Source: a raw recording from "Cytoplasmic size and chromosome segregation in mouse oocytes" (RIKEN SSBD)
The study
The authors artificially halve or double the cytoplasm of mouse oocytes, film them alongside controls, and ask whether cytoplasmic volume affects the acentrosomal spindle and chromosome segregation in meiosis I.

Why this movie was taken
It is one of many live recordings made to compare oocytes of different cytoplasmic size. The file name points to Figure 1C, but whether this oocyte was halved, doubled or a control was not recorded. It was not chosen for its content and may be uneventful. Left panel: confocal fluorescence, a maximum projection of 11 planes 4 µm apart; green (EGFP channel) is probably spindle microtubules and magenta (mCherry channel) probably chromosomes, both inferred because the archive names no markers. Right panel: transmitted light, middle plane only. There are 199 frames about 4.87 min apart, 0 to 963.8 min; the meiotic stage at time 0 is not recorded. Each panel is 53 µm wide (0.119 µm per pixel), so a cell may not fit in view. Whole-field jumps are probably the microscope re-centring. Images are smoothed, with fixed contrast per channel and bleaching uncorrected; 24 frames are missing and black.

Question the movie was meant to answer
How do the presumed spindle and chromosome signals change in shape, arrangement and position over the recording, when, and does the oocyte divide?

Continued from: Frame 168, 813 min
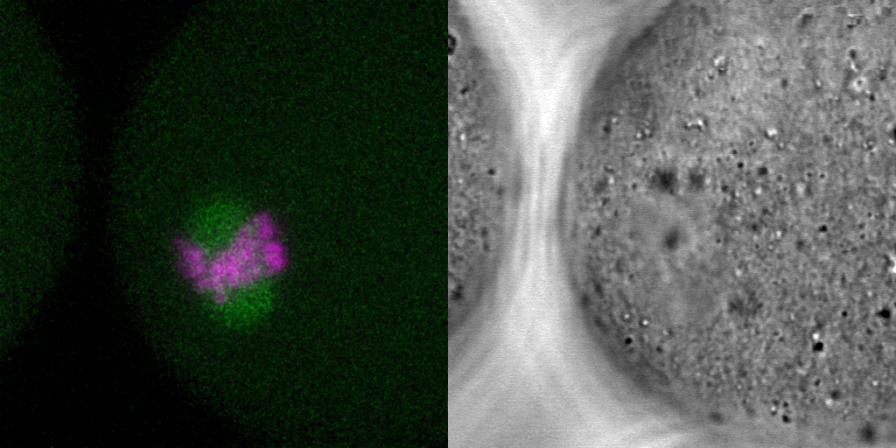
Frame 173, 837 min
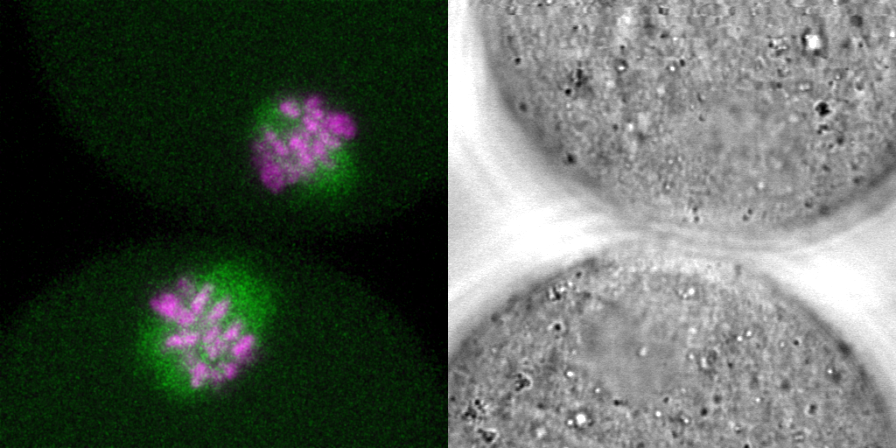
The neighbouring oocyte remains in metaphase or late prometaphase, with its spindle turning but not dividing. Its chromosomes form a rounded cluster at 818 min, a tight oblique band at 823 min, then a broad, uneven group by 837 min, while the spindle stays about 16 µm long. The two-row look at 828 min does not open into separating sets, unlike our first oocyte's anaphase, when they were already about 10 µm apart at first sight. Tilt probably explains most of this.

Its spindle moves away from the cortex facing our oocyte and now lies about 10 µm from another stretch. Granule clusters also move in and out of focus, so rolling is likelier than migration.

A third oocyte enters view; our first oocyte's edge was still visible as it appeared. Its larger spindle, about 20 µm long, carries many rods, most running roughly along its axis. They resemble bivalents stretched by opposing poles, which suggests meiosis I, but without its history meiosis II remains possible.

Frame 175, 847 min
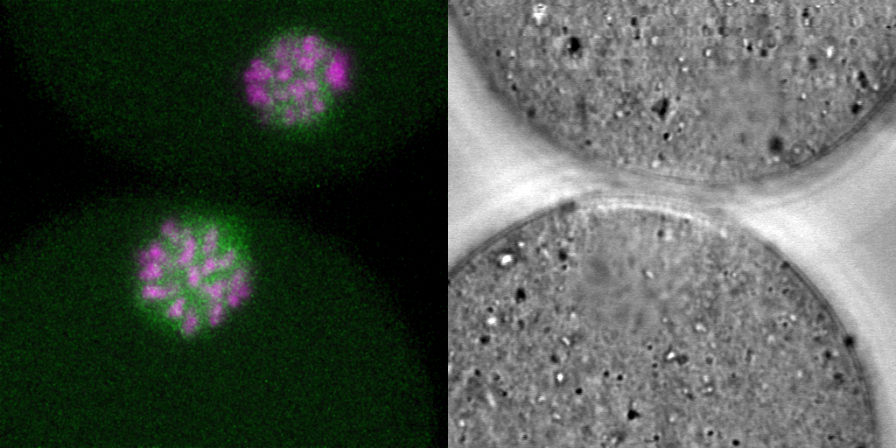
Both oocytes stay in metaphase or late prometaphase, and their spindles turn toward an end-on view without separating chromosomes. In the third oocyte, bivalents or dyads spread from a broad band into a filled rosette about 13 µm across by 847 min. Microtubules that flanked them as two poles at 837 min now lie mostly beneath or among them. The neighbour's cluster likewise opens into separate bodies and its poles disappear from the sides. Foreshortening explains both better than loss of poles or scatter. The granules change and the outlines sharpen, so rolling and a focus shift probably contribute.

The third oocyte shows roughly 15 to 18 resolvable bodies, compatible with 20 after overlap. Several remain rod-like, many pointing outward, unlike the dots the first oocyte showed end-on in meiosis I and closer to its meiosis II rosette. This weakens my meiosis I suggestion, although residual tilt could keep bivalents rod-like.

The third oocyte's spindle remains about 9 µm from the facing cortex, so it shows no migration.

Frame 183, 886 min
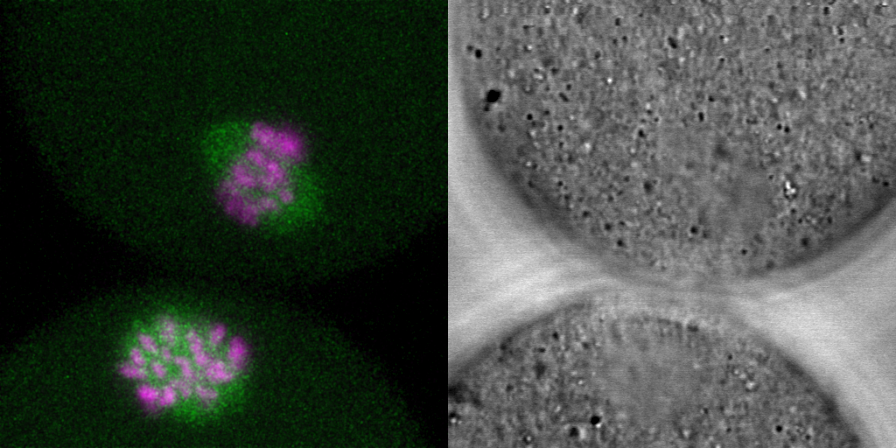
Both oocytes remain in metaphase or late prometaphase, and neither separates its chromosomes. The neighbour's spindle tips from its nearly end-on view to side-on within 5 min: by 852 min two microtubule-rich poles flank an uneven chromosome band, which is clearest at 862 min. Poles reappearing this fast confirm that foreshortening hid them at 847 min. At 871 min one chromosome body projects about 4 µm toward a pole, but it is not distinct afterward, probably reflecting oscillation or attachment correction. The band then broadens as the axis turns roughly 35 to 40° by 886 min, so tilt explains most of this. The spindle stays about 16 to 17 µm long and about 12 µm from the facing cortex, with no clear migration.

The third oocyte's rosette flattens to about 15 by 11 µm as its plate begins tilting toward edge-on. Many rods lie roughly parallel along the short direction at 881 min, again compatible with bivalents under tension, so meiosis I remains possible. Its spindle centre lies 6 to 7 µm from the facing cortex, slightly closer, but rolling and focus changes prevent calling this migration.

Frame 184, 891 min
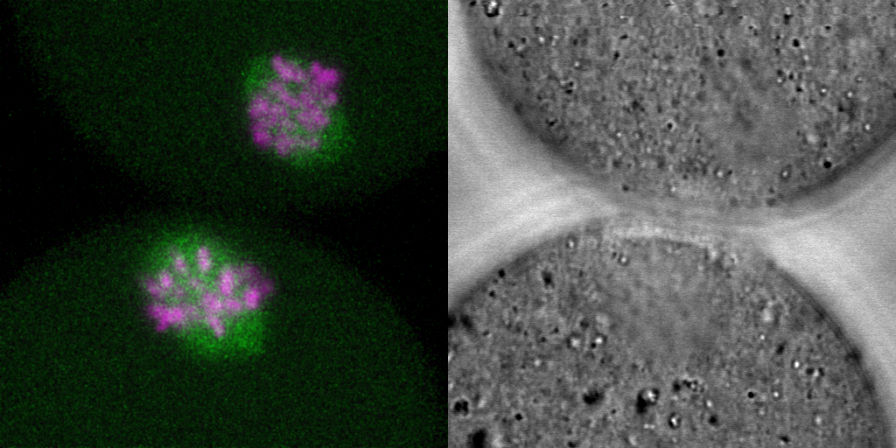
Both oocytes remain in metaphase or late prometaphase, and their spindles tilt in opposite senses without separating chromosomes. The third oocyte's plate continues toward edge-on: presumed microtubules now extend beyond the chromosomes on both sides, where they mostly showed on one side before, giving a spindle about 18 by 13 µm in projection. Several rods point along this axis, as expected if kinetochores pull toward opposite poles. One rod projects toward the deeper pole, perhaps through residual tilt or incomplete alignment. The rods still suit stretched bivalents but do not settle meiosis I or II.

The neighbour's oblique band meanwhile opens into a roughly 11 to 12 µm cluster of separate bodies and its poles become less distinct, so its spindle is turning back toward end-on. Because the two tilts differ, a shared focus shift cannot explain them; each oocyte probably rolls independently, and shuffled granules support this. Spindle-to-cortex distances hold at about 12 and 7 µm, so neither shows migration.

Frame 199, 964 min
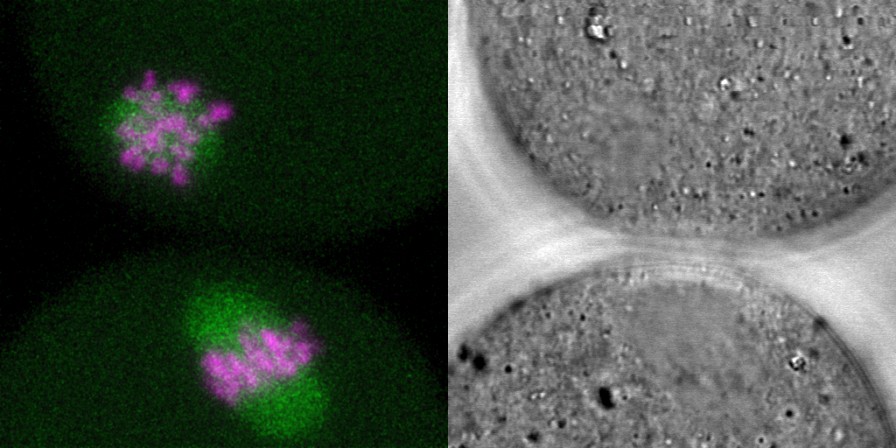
Both oocytes end the recording still in metaphase or late prometaphase, with their spindles turning but no chromosome separation. The third oocyte's tilt at 891 min was only transient: its chromosomes form a nearly end-on rosette by 905 min. By 935 min microtubule-rich poles reappear on both sides, and by 949 to 964 min the chromosomes form a band between them. This side view gives a spindle about 22 by 12 µm. Its length is close to the first oocyte's meiosis I spindle, but its width matches that cell's meiosis II spindle rather than the roughly 16 µm of meiosis I, and its end-on rods also recalled meiosis II. Its stage therefore stays undecided, and differing cells could mislead either way. Its centre now lies about 12 µm deep, yet one pole ends only 2 to 3 µm from the facing cortex, so turning explains this better than retreat.

The neighbour briefly shows a side-on, 17 by 9 µm spindle at 925 min, then a rosette with one body projecting at its rim. This spindle is smaller than either of the first oocyte's, which suits meiosis II better than meiosis I but does not prove it. It also shifts along the cortex, probably by rolling. Only the first oocyte was seen to divide, and whether these two eventually do is unknown.

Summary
A prophase-arrested mouse oocyte re-enters meiosis, builds a spindle without centrosomes and divides very unequally. Its germinal vesicle, intact at 15 min, is gone by 24 min as the chromatin condenses. By 49 min the presumed microtubules gather among the chromosomes, which form a prometaphase belt by 122 min. The spindle elongates before the bivalents reach the equator at 185 to 204 min. It then turns repeatedly, probably largely through rolling of the oocyte, while alignment stays uneven. Its centre drifts from about 18 µm to 10 to 12 µm from the visible cortex and stays there from 385 to 482 min, then appears 15 to 16 µm deep at 501 to 526 min.

Homologues part between 531 and 535 min as the spindle moves to about 10 µm from the cortex by 550 min. The spindle axis points outward by 560 min, and the midzone pinches from 574 to 613 min, leaving a polar body. The retained chromosomes stay condensed and surround new microtubules; the spindle is bipolar by 652 min and carries an imperfect metaphase II plate from about 681 min. From 803 to 813 min the view passes to a neighbouring oocyte, later joined by a third; neither separates its chromosomes by 964 min.

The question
The movie clearly answers this for the first oocyte through meiosis I: diffuse nuclear chromatin (0 min) becomes a belt (122 min), then an uneven metaphase band (219 to 531 min). The chromosomes separate by 535 min, and the oocyte divides asymmetrically, with a polar body at 638 and 681 min. Final membrane severing is not resolved.

Spindle position is only partly answered, because rolling and projection can mimic or hide migration. The first oocyte's fate after 798 min is unknown; 813 to 964 min show other oocytes of uncertain meiotic stage that do not divide. The effect of cytoplasmic volume cannot be judged without this oocyte's treatment and comparison cells.

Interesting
1. The spindle seems to approach the cortex in two phases: a slow approach before anaphase, and about 5 µm more between 526 and 550 min, as homologues part and the cortex bulges. A migration after anaphase onset, driven by actin once Cdk1 falls, is known in mouse oocytes [PMC6168559] and limits polar body size; this polar body is still large, about 23 µm across. I have moderate confidence in the late approach and low confidence that it is migration rather than rolling. Full-depth imaging with membrane and actin labels could relate spindle travel to polar body volume.

2. Bivalents are still unevenly aligned shortly before anaphase, and two chromosomes later lie outside the metaphase II group (764 min), one of them still apart at 784 min. Lenient checkpoint control and unstable attachments could explain both, although tilt contributes. I have moderate confidence in the outliers and low confidence in their cause. Kinetochore labels, cold-stable microtubule assays and chromosome counts would distinguish misattached dyads from separated sisters.

3. The polar body keeps condensed chromosomes among microtubules at 681 min, so it may share the oocyte's meiosis II cytoplasmic state. I am fairly confident of the condensation, but not that a functional spindle forms. A Cdk1 activity sensor and pole markers would test this.

